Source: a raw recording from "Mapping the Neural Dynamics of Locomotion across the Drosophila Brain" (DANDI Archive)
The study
The authors image the whole brain of head-fixed adult female Drosophila by volumetric two-photon microscopy for 30 min while each fly walks or rests on a tracked ball, and ask where activity relates to starting to walk, forward speed and turning.

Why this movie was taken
It is one of several flies recorded alike; this 80.33 s excerpt (152 volumes, 1.9 per second) comes from a stretch with highly variable ball movement. No stimulus is listed. All neurons express GCaMP6f (nSyb-Gal4; brighter means more calcium); myr::tdTomato is in the genotype but not shown. Top left: raw fluorescence averaged through depth, not motion corrected (1.99 µm pixels). Other panels: motion-corrected, high-pass filtered, z-scored, atlas-registered activity in anterior (top right), middle (bottom left) and posterior (bottom right) slabs, smoothed in space and over 3 frames. Dorsal is up, optic lobes at the sides; the view may be mirrored. Single neurons are not resolved; fine mottling is photon noise. In 2 s averages, the fly walks and turns for much of the clip (forward up to 2.3 mm/s, turning up to 89 degrees/s), nearly still at about 10-12, 14-16, 26-28, 34-36, 46-48, 60-62 and 68-70 s.

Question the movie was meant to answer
Does brain activity vary with the fly's walking, turning and resting, and if so where and when?

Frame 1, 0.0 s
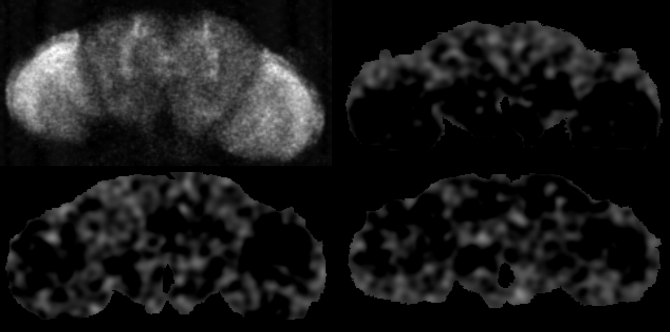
This is the brain of an awake fly walking on a ball. The optic lobes at the sides process vision. Between them, the central brain holds the mushroom bodies (learning), the central complex (heading and steering) and premotor neuropils, whose descending neurons carry commands to leg circuits in the nerve cord. The nerve cord sends back ascending signals about movement. When neurons fire, calcium enters and GCaMP6f brightens, so each patch pools the activity of many neurites. In other fly recordings, walking raises activity across much of the brain, and turning adds left-right differences in smaller regions. The experiment asks whether this brain follows the same rule as the fly moves and pauses, though correlation alone cannot separate motor command from feedback or arousal.

At the start the brain shows no coherent activation. Z-scored activity is low and patchy in all three slabs, with only slightly stronger spots in the central posterior brain, which noise could produce. The fly is not in a listed pause, so weak activity here does not establish rest. The optic lobes have the brightest raw fluorescence, but that also reflects indicator amount and neuropil density. Paired vertical streaks in the dorsal central brain are probably mushroom body lobes.

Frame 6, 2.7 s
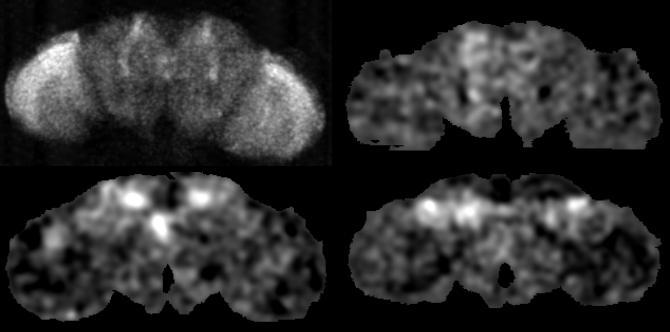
Neurons in the dorsal brain have fired together in a burst, on top of a smaller, more general rise. Activity stays low until about 1.6 s. Within the next second, calcium climbs first on one side of the dorsal posterior and middle brain, then on both. By 2.7 s, mirror-image spots flank the midline in the superior protocerebrum, with another near the midline just below, possibly in the central complex. The posterior brain has a lateral pair, probably near the mushroom body calyces, plus a stronger medial patch on the side that rose first.

This bilateral symmetry and growth over successive volumes argue against photon noise, although temporal smoothing blurs the onset. The anterior brain also brightens, but its flat-edged ventral part may be partly an imaging effect. The burst comes as the fly speeds up: the ball averages 0.6 mm/s over the first 2 s, then 1.7 mm/s, and turning doubles to 52 degrees/s. Walking drive is therefore a likely cause, but forward walking and turning rise together and arousal is not measured, and the side bias alone does not show a turn.

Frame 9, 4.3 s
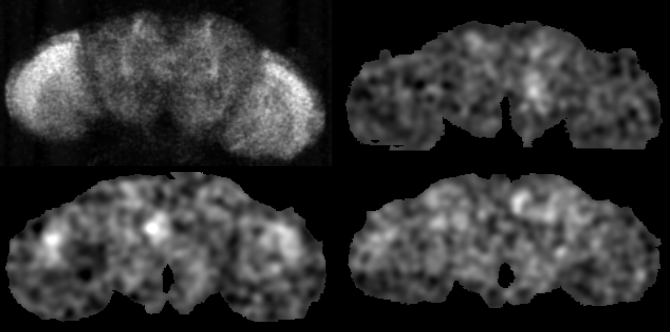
The dorsal burst peaks and then collapses within about a second, while a few neuron groups stay active. At 3.2 s both sides of the posterior and middle dorsal brain are strongly active, and the anterior brain joins with paired patches flanking the midline in its ventral part. This pairing, away from the flat edge, makes a neural origin likelier there. By 4.3 s the superior protocerebral pair has fallen to half its peak or less. GCaMP6f clears within a fraction of a second, so firing probably dropped abruptly, with frame smoothing stretching the decline.

The near-midline patch outlasts its neighbours, implying continued firing. Optic lobe activity rises first on one side, then on both, perhaps because movement modulates visual neurons. The posterior bias reverses, with the later side fading last, so the sides differ partly in timing, as a turn might produce. The fly does not slow: the ball averages 2.0 mm/s over 4-6 s, slightly faster than before, and the central brain as a whole stays above its average. The dorsal burst therefore looks like a transient at the speed-up, not a readout of speed itself.

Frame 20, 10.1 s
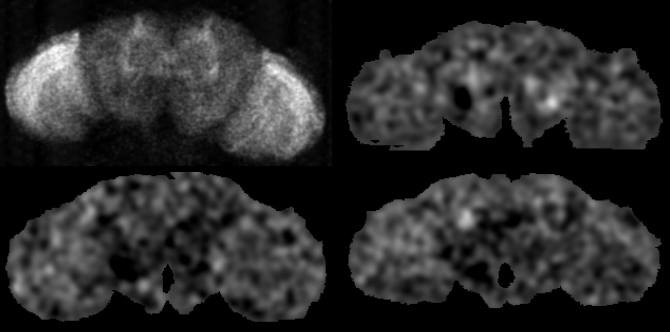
The central brain fires in two more broad waves, then quietens as the fly reaches its listed pause at about 10-12 s. The near-midline group has lost its compact peak by 5.3 s. A patch in one dorsal optic lobe stays active until about 9 s, far longer than GCaMP6f decay or frame smoothing explains, so those neurons, probably visual, keep firing. Its partner on the other side is weaker and briefer.

At 6.4 s the dorsal anterior and posterior brain brightens on both sides, but edge-hugging dark bands at 5.3-6.4 s suggest brain movement contributes. The dorsal posterior rise at 9.0 s is cleaner: both sides brighten without such bands. By 10.1 s the middle and posterior central brain falls to or just below its average while the optic lobes change less. The unfiltered raw fluorescence of the central brain falls too, so the high-pass filter did not create the dip. This fits loss of walking-related drive, though one pause is weak evidence. One posterior spot and an anterior ventral patch remain active, so the quieting is incomplete.

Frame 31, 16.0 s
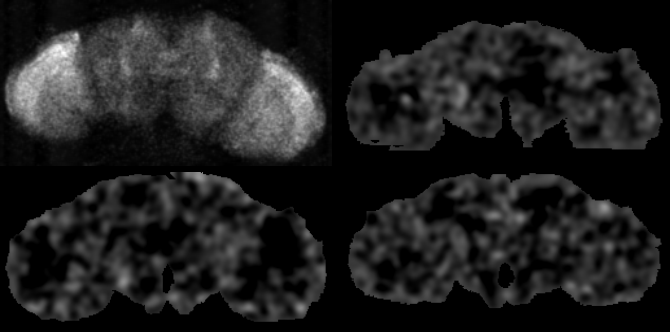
The brain completes a quiet-active-quiet cycle that matches the fly's listed pause, movement and pause. During the 10-12 s pause the last active groups fade, and by 11.2 s dorsal patches in both optic lobes drop below average. As the pause ends, calcium rises broadly at 12.2-12.8 s. It rises most in one dorsal optic lobe and in the posterior dorsal brain on the same side, as a turn-related signal might, though no turn direction is given to test this. By 13.8 s that side is fading while a dorsal posterior spot on the other side and an anterior patch beside the midline brighten briefly.

In the second pause the central brain dips by 14.9 s, and the optic lobes sink further by 16.0 s. Their lows again come later, so visual neurons may lose drive more slowly, although one lobe is already partly low at 14.9 s. A second matching pause strengthens the link to movement. Raw fluorescence, which is not filtered, is also about 9% below its clip average by 16.0 s, so the low is not a filter product, although small brain shifts here may add to it.

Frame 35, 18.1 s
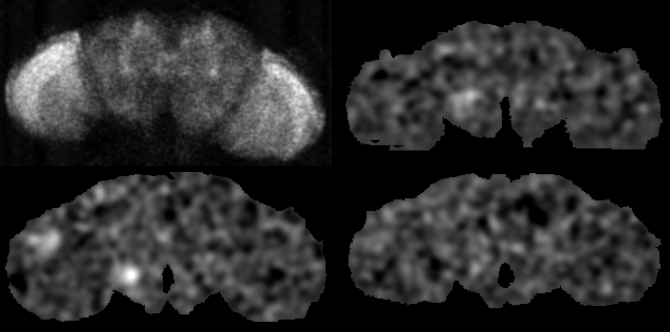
As the listed pause gives way to movement, neurons on one side of the ventral central brain switch on while the posterior brain is still quiet. The posterior dorsal brain sinks lowest on both sides at 16.5 s and is back near average by 18.1 s. This low is as late as the optic lobes' low, so it weakens my earlier idea that the optic lobes simply lag the central brain. The pause times come from 2 s averages, so the fly may still have been resting, although brain movement could deepen so broad a dip.

An anterior ventral patch grows from 16.5 s and is strong by 17.0 s. A compact middle-slab patch beside the oesophagus follows by 17.6 s, then one in the optic lobe on the same side by 18.1 s. No equally strong partner appears opposite. The central patches may include the lateral accessory lobe, a premotor region linked to steering in other fly studies, so a turn is plausible but untested here.

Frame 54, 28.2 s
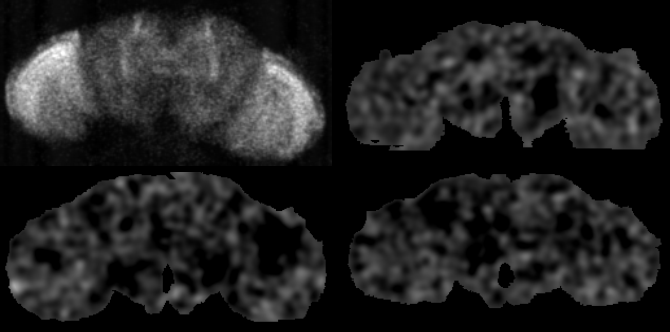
The brain goes from bilateral firing to its third quieting at a listed pause, with an earlier dip at a brief near-stop. By 19.7 s the anterior ventral activity has shifted its peak to the opposite side, because that side surges while the first stays moderately active, and dorsal patches in both optic lobes are active. The earlier one-sidedness was therefore a phase, which could reflect successive turns, though turn direction is untested. The optic lobes stay strong at 21.3 s as the anterior patches fade. Activity falls by 23.4 s as the ball almost stops moving forward (0.1 mm/s over 22-24 s, with slow turning), so this dip also fits lost walking drive.

Activity partly recovers at 25.0 s as the fly walks again at 1.7 mm/s. The ventral central brain then drops first, on both sides, at 26.6 s, including anterior sites that fired at 19.7 s. The optic lobes and posterior dorsal brain sink only by 28.2 s, near the pause's end. This partly revives the lag idea: ventral, possibly premotor, neuropils may lose drive before visual and posterior dorsal neurons. Raw fluorescence dims too, so filtering does not explain these lows.

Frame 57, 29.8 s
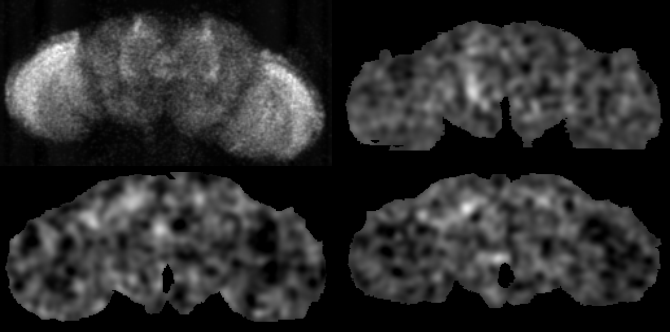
The central brain restarts after the listed pause, while the visual neurons stay quiet. At 28.7 s activity is still low, and the posterior dorsal brain is deeply below average on one side. By 29.3 s anterior ventral patches have brightened on both sides of the midline, and dorsal activity is starting in the middle slab. At 29.8 s the dorsal brain is active in all three slabs, most strongly on the side that had been lowest. Compact patches also appear near the midline, possibly in the central complex, and just above the oesophagus.

Much of both optic lobes remains below average in the middle and posterior slabs. Ventral sites thus lead both the quieting and the recovery here, strengthening the idea that visual neurons follow later. Renewed walking probably drives the rise, with its side bias perhaps reflecting a turn. Raw fluorescence also brightens in the dorsal central brain, so z-scoring alone does not create the rise, though brain movement could contribute.

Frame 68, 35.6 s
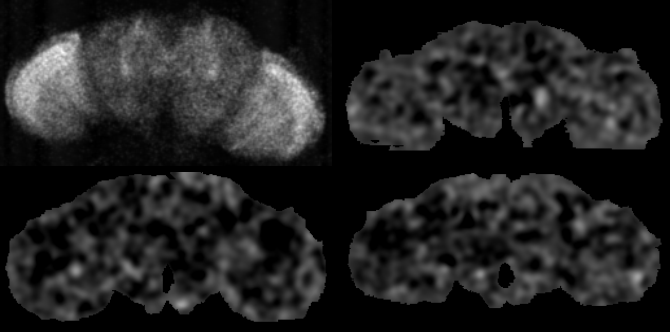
The central brain finishes its burst, shifts its activity between sides and enters a fourth quieting at the listed 34-36 s pause. At 30.9 s the near-midline group peaks, while a ventral patch beside the oesophagus and the optic lobe on that same side brighten, so visual neurons again follow the central restart. By 31.9 s most middle-slab activity has collapsed, leaving an anterior ventral patch on that side and a posterior dorsal spot opposite, although the fly still walks at about 1 mm/s.

By 33.0-33.5 s, weaker activity spans both sides of the ventral central brain, though much of the optic lobes is already low again. This weakens my idea that visual neurons lose drive last; the order varies between pauses. The central brain darkens by 34.6 s and further by 35.6 s, fitting lost walking drive; the unfiltered raw signal dims by about 5% as well. One anterior ventral patch stays bright, now on the opposite side, so these possibly premotor neurons are not simply switched off by stopping. Successive turns could explain the side change, but that is untested.

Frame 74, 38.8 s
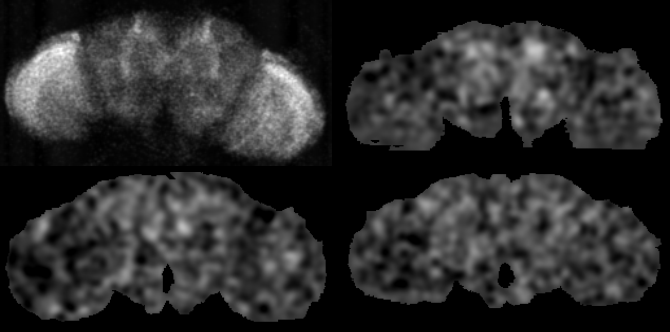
The brain stays quiet while the fly barely moves, then the central brain restarts on both sides as walking resumes. After the listed pause ends at 36 s the ball still averages only 0.4 mm/s with 9 degrees/s of turning until 38 s, so the extra 2 s of quiet fit near-rest and not a slow brain. The anterior ventral patch that outlasted the stop fades by about 36.7 s, so those neurons may have been slow to lose drive rather than independent of walking, as I suggested. Dorsal optic lobe neurons keep sinking on both sides and are lowest near 37.2 s, again after the central brain has quietened.

Weak activity returns at the same anterior ventral site from about 37.8 s. By 38.3 s calcium rises across the central brain, and by 38.8 s paired anterior dorsal patches flank the midline, perhaps in or near the mushroom body lobes, with a near-midline spot in the middle slab. The optic lobes recover less, one more than the other, supporting a central-first restart. The ball jumps to 1.9 mm/s over 38-40 s, so renewed walking probably drives this, though 2 s averages cannot order the two.

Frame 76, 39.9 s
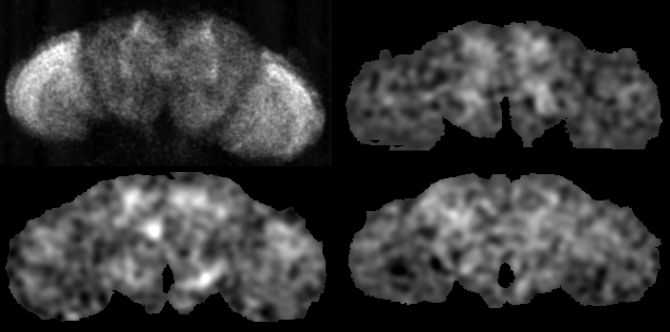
The restart grows into a strong bilateral burst, centred on the middle of the brain. By 39.4 s both sides of the superior protocerebrum are active in the middle slab, and the posterior dorsal brain rises more weakly, mainly on one side. The near-midline activity, earlier stronger on one side, fades there while a spot just across the midline becomes intense. If this is the central complex, the fly's heading or steering signal may have shifted, but the slab cannot resolve that.

Ventral neurons beside the oesophagus begin to fire by 39.4 s and are strong by 39.9 s in an elongated patch on one side, with a weaker partner opposite. The middle-slab optic lobe on that side brightens too, repeating the pairing seen at about 18 and 31 s, as turning might produce. Posterior ventral optic lobes remain partly low. Here the dorsal neurons reach their peak slightly before the ventral ones, so ventral sites do not consistently lead. The raw brain hardly shifts in plane during the burst and brightens by 7-9%, so movement is unlikely to create it.

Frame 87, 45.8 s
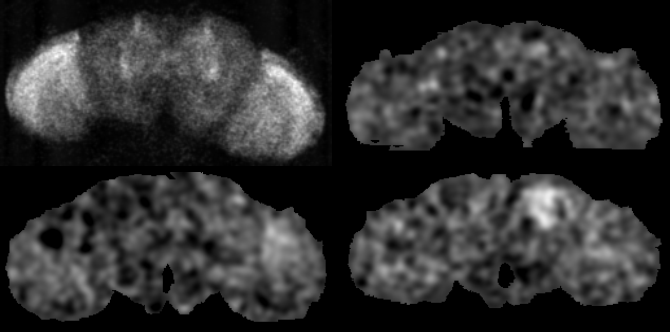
The central brain fires a second bilateral burst about 3 s after the first, then falls quiet as the fly slows toward its fifth listed pause (46-48 s). By 41.5 s the superior protocerebrum has dropped to near average while the fly still walks fast, and dorsal patches in both optic lobes have brightened, so visual neurons peak after the central burst. At 42.6-43.1 s the superior protocerebral pair fires again, with paired posterior dorsal spots, anterior dorsal neurons and the near-midline group, which had only partly faded. That group therefore fires with each burst and does not simply outlast the first.

The optic lobe patch on the side of the earlier ventral activity stays strong until 44.7 s; its partner fades sooner. The ventral patch there weakens by 42.0 s and returns at 43.6 s with an anterior patch on that side. The ventral and optic lobe sites therefore share a side bias but not a time course, weakening their pairing.

The ball slows from 2.0 to 0.9 mm/s after 44 s, and by 45.8 s the middle and anterior central brain is near or below average. A posterior dorsal group on that same side, dimmed at 44.7 s, fires again over a broad patch, which may reflect a last turn or another state; both are untested.

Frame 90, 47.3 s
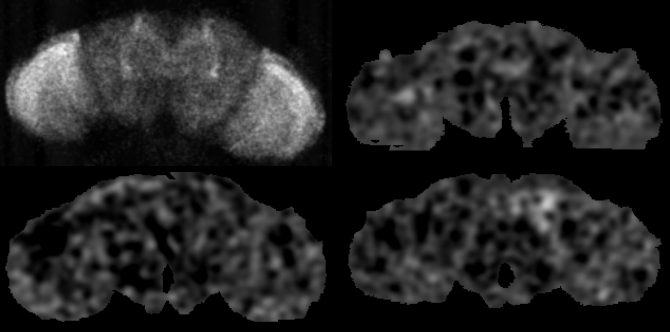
The brain settles into its fifth listed pause, with most regions losing activity while one posterior dorsal group switches off late. The ventral central brain around the oesophagus is already low on both sides by 46.3 s, and the low spreads through the middle slab by 47.3 s. The optic lobe that had stayed active loses its patch by 46.8 s and has low spots by 47.3 s. The dorsal part of its partner was low from the start and sinks further, so the two lobes again lose drive at different times, with the central brain leading only one of them.

The posterior dorsal group, perhaps near the mushroom body calyx, is still strong at 46.3 s, then weakens and breaks up by 47.3 s. Its neurons probably fired into the start of the pause, although smoothing and calcium decay stretch the fade. A last turn remains possible, but so does a signal of stopping or of changed arousal. Raw fluorescence dims by several percent as well, so the widespread low is not a filter effect.

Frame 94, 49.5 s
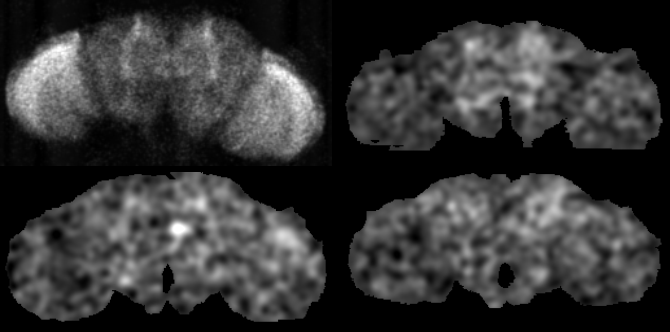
The central brain restarts within about a second of the listed pause ending at 48 s, as the ball jumps to 1.9 mm/s and 75 degrees/s of turning. The late posterior dorsal group has almost gone by 47.9 s, so its firing did not outlast the stop for long. Activity is still weak at 48.4 s, then by 48.9 s calcium rises in the central brain of all three slabs, with a ventral patch beside the oesophagus and a weaker partner opposite. The superior protocerebrum follows only by 49.5 s, so here ventral neurons lead the dorsal ones.

A near-midline spot also appears at 48.9 s and is intense by 49.5 s, but just across the midline from the spot of 39.9-43.1 s, while paired anterior regions strengthen. If it lies in the central complex, its neurons may be resuming heading or steering signals as walking returns. One optic lobe still has deep lows at 48.9 s and recovers only weakly, again fitting a central-first restart. The other gains a dorsal patch by 49.5 s, on the side opposite the stronger ventral patch, which further weakens their proposed same-side pairing. Renewed walking probably drives the rise; a turn remains untested.

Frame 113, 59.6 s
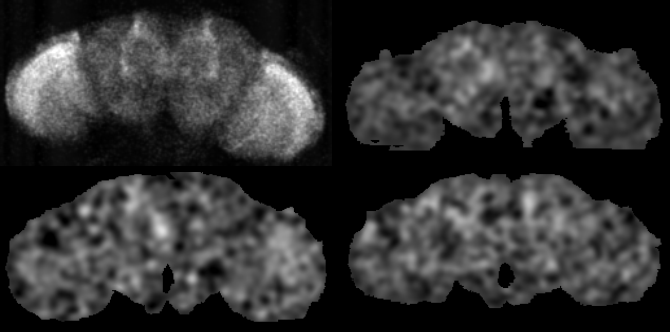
The central brain fires a second burst during this stretch of walking, then eases back toward its average before the next listed pause at 60-62 s. The near-midline group loses its peak by 51.1 s as both optic lobes brighten. At 54.3 s an anterior ventral region fires strongly on one side, with posterior dorsal neurons and the optic lobe on that side and a renewed near-midline patch. That lobe was active from 49.5 s, so its pairing with the ventral site looks loose.

By 56.4 s the anterior ventral peak lies on the other side, mainly because the surging side has faded while the other stays moderately active. Successive opposite turns could produce this, though it remains untested. The posterior dorsal group does not switch and stays active until 58.0 s, so it probably carries a different signal.

By 58.0 s the central brain is near average and only the opposite dorsal optic lobe is deeply low, as the fly slows to about 1 mm/s with its weakest turning of this bout. By 59.6 s near-midline and dorsal activity has returned, on the near-midline side used at 39.9 s. Over 58-60 s the fly turns faster than at any other time (89 degrees/s) while moving forward at only 0.6 mm/s, so turning may contribute to this rise.

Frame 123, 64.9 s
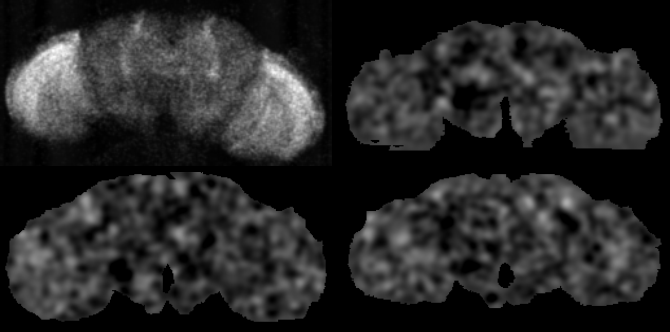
The central brain quietens only partly during the sixth listed pause, as selected ventral neurons fire while the ball is nearly still. At 60.6-61.2 s calcium is low beside and above the oesophagus, yet an anterior ventral patch strengthens on one side while its counterpart is deeply low. Paired posterior dorsal spots also persist. By 62.2 s that patch peaks and compact middle-slab patches flank the oesophagus on both sides. Their start within the pause suggests preparation to walk: in other flies, regions around the oesophagus rise before spontaneous walking (PMC10168698). Grooming, which activates ventral neuropils locally without a brain-wide rise (PMC6395010), or mouthpart movement would also escape the ball; none is tested. The anterior site could also lie in the antennal lobe (smell), so my premotor label is uncertain.

By 63.3 s, with the fly walking and turning again, the posterior central brain rises on both sides as the ventral patches fade, and optic lobe patches follow at 63.8 s, another central-first restart. The rise is brief because the walk is brief: forward movement is absent again over 64-66 s and turning is slow, and by 64.9 s the central brain is low. The deepest lows lie where the ventral patches fired.

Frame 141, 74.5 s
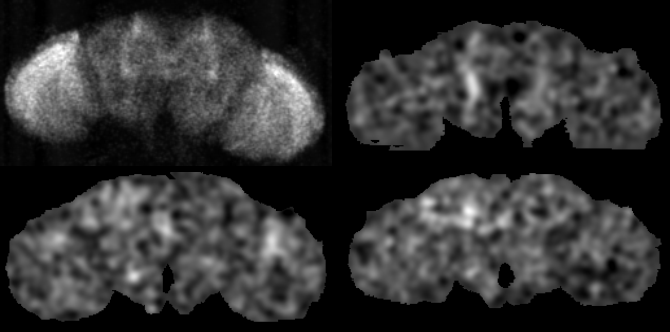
The brain goes through its seventh listed pause and then restarts from the ventral brain, ending in a strong one-sided central burst. Before the pause, from 66.5 to 68.1 s, activity is weak and patchy while the fly walks at about 1.0 mm/s, so slow walking need not drive a large burst. At 69.7 s calcium is low across the brain, including both sides of the oesophagus. The central brain is lowest at about 70.2-70.8 s. Over 70-72 s the ball turns at 36 degrees/s without net forward movement, so turning need not bring high activity, unless it came late in that interval. Ventral neurons on both sides of the oesophagus recover by 71.3-71.8 s while the optic lobes are at their lowest, again losing drive late; raw fluorescence is low too.

By 72.9 s activity has risen broadly, strongest in one dorsal optic lobe, so visual neurons do not always lag the recovery. At 74.5 s, with walking faster, anterior neurons beside the midline fire in an elongated patch, perhaps along the mushroom body lobes, with posterior dorsal neurons on the same side. Brain movement could sharpen the anterior patch. The active optic lobe lies opposite, further weakening the same-side pairing; turn direction remains untested.

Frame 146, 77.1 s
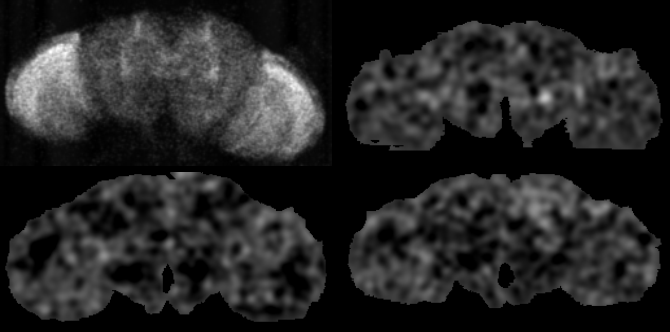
The central burst peaks, becomes more bilateral and then collapses as the fly stops. At 75.0 s, posterior dorsal neurons on the leading side reach their peak, the near-midline group fires strongly, and the anterior strip gains a partner across the midline. The burst I called one-sided was therefore partly a staggered start. The paired strips fit mushroom body lobes, but slight brain movement across such bright structures could also produce them.

By 76.1 s the leading posterior group and the near-midline group have faded, while a smaller posterior dorsal spot fires on the other side. Successive opposite turns could explain this shift, untested. Brief anterior ventral spots on one side at 76.1 s and the other at 76.6 s are too weak to count as a clear switch. Visual neurons in the active optic lobe outlast the central burst, fading after 76.1 s.

By 77.1 s calcium is low around the oesophagus on both sides, and deeply low in the other optic lobe. The ball records no forward movement and only 9 degrees/s of turning over 76-78 s, after 1.6 mm/s before, so the collapse fits lost walking drive like the earlier pauses.

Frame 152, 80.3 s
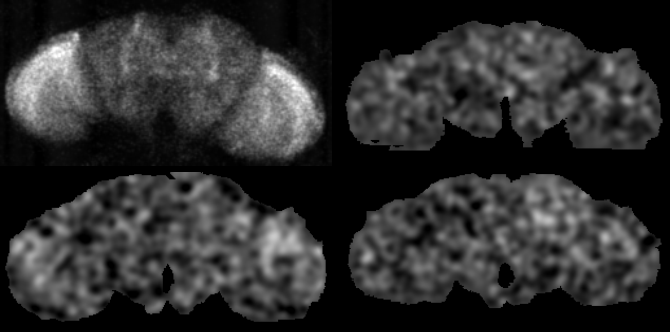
The brain recovers from the low of this brief stop and ends the clip in a moderate, lopsided rise. Calcium is lowest across the posterior central brain at 77.7 s, and the anterior ventral patch fades by 78.2 s. Activity returns broadly but weakly from 78.7 s, with brief posterior patches beside the oesophagus at 79.3 s. Both dorsal optic lobes begin to brighten by about then too, including the one that had been deeply low, so visual neurons recover almost together with the central brain. By 79.8-80.3 s a posterior dorsal group is active on the side that took over at about 76 s, alongside the stronger optic lobe. The ball moves again over 78-80 s (1.1 mm/s, 74 degrees/s), so resumed walking with strong turning probably drives the rise.

Overall, central brain activity follows movement closely: its 2 s averages rise and fall with forward speed (correlation 0.83), and every stop, including short ones at 22-24, 64-66 and 76-78 s, brought widespread though incomplete quieting. Optic lobe activity follows by about half a second on average. Dorsal bursts that faded during continued walking, and differences between sides and regions, show that speed is not the whole signal. The clip cannot separate command from feedback or arousal.

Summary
Walking engages a distributed circuit: descending neurons carry commands to the legs, while ascending signals report movement back to the brain. GCaMP6f shows pooled calcium from many neurites in each region.

This brain alternated between bursts and quieting. Dorsal neurons fired bilaterally at 2.7-3.2 s as the fly sped up, then fell to half or less by 4.3 s while it kept walking. Activity was low around all seven listed pauses, for example at 11.2, 34.6-35.6 and 69.7 s, and at three shorter near-stops (23.4, 64.9 and 77.1 s). Broad activity returned with walking, as at 12.2-12.8, 29.8, 38.8-39.9, 49.5 and 74.5 s, and a second bilateral burst came at 42.6-43.1 s. The optic lobes followed the central brain by about half a second on average, but not always.

Smaller groups kept their own timing. Ventral sites beside the oesophagus rose before the dorsal brain at several restarts (17.6, 48.9 and 71.3-71.8 s), and a posterior dorsal group stayed active into the 46-48 s pause. The clip ended in a moderate, lopsided rise.

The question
Yes for walking and rest. In 2 s averages, central brain activity followed forward speed (correlation 0.83; 0.78 in raw fluorescence, so filtering does not create it), and four other flies recorded alike gave 0.71 to 0.86. Every stop brought widespread quieting, clearest at 11.2, 35.6, 47.3 and 69.7 s. Speed is not the whole signal: dorsal bursts faded at 4.3 and 41.5 s during fast walking, and ventral patches fired during rest at 61.2 s.

Turning is only partly answered. Turning speed also correlated (0.69), but it rises and falls with walking, and forward speed was the better predictor in this fly. One-sided activity at 18.1 and 54.3 s is compatible with turns, but no turn direction is given, and the left-right difference at the anterior ventral sites did not grow with turning speed. Averaged behaviour times and temporal smoothing blur the order of events, and correlation cannot separate command from feedback or arousal.

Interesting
1. Anterior ventral sites were often one-sided. One side surged over a steadier partner at 19.7 and 54.3 s, and at 60-62 s one side rose while the other was deeply low. They shared their side bias with the patches beside the oesophagus (correlation 0.52) but not with the optic lobes. It could be steering activity in or near the lateral accessory lobe, or antennal lobe activity. I am fairly sure of the asymmetry, unsure of its meaning. Test it by aligning the left-right difference to signed turning, then imaging and silencing identified steering neurons.

2. A near-midline spot recurred with most bursts, on one side of the midline at 30.3, 39.9-43.1, 60.1 and 75.0 s and on the other at 49.5 and 54.8 s. It might be central complex heading or steering activity. Recurrence and side change are fairly secure, identity is a guess. Test it with cell-type-specific GCaMP in darkness and with a controlled visual cue.

3. Ventral neurons fired during the 60-62 s pause, before the posterior rise at 63.3 s. This could be walking preparation, since regions around the oesophagus rise before spontaneous walking in other flies (PMC10168698), or grooming, which activates ventral neuropils locally (PMC6395010). Confidence is low, from one event. Test it with high-speed video of the body over many pauses, using the tdTomato channel to exclude brain movement.

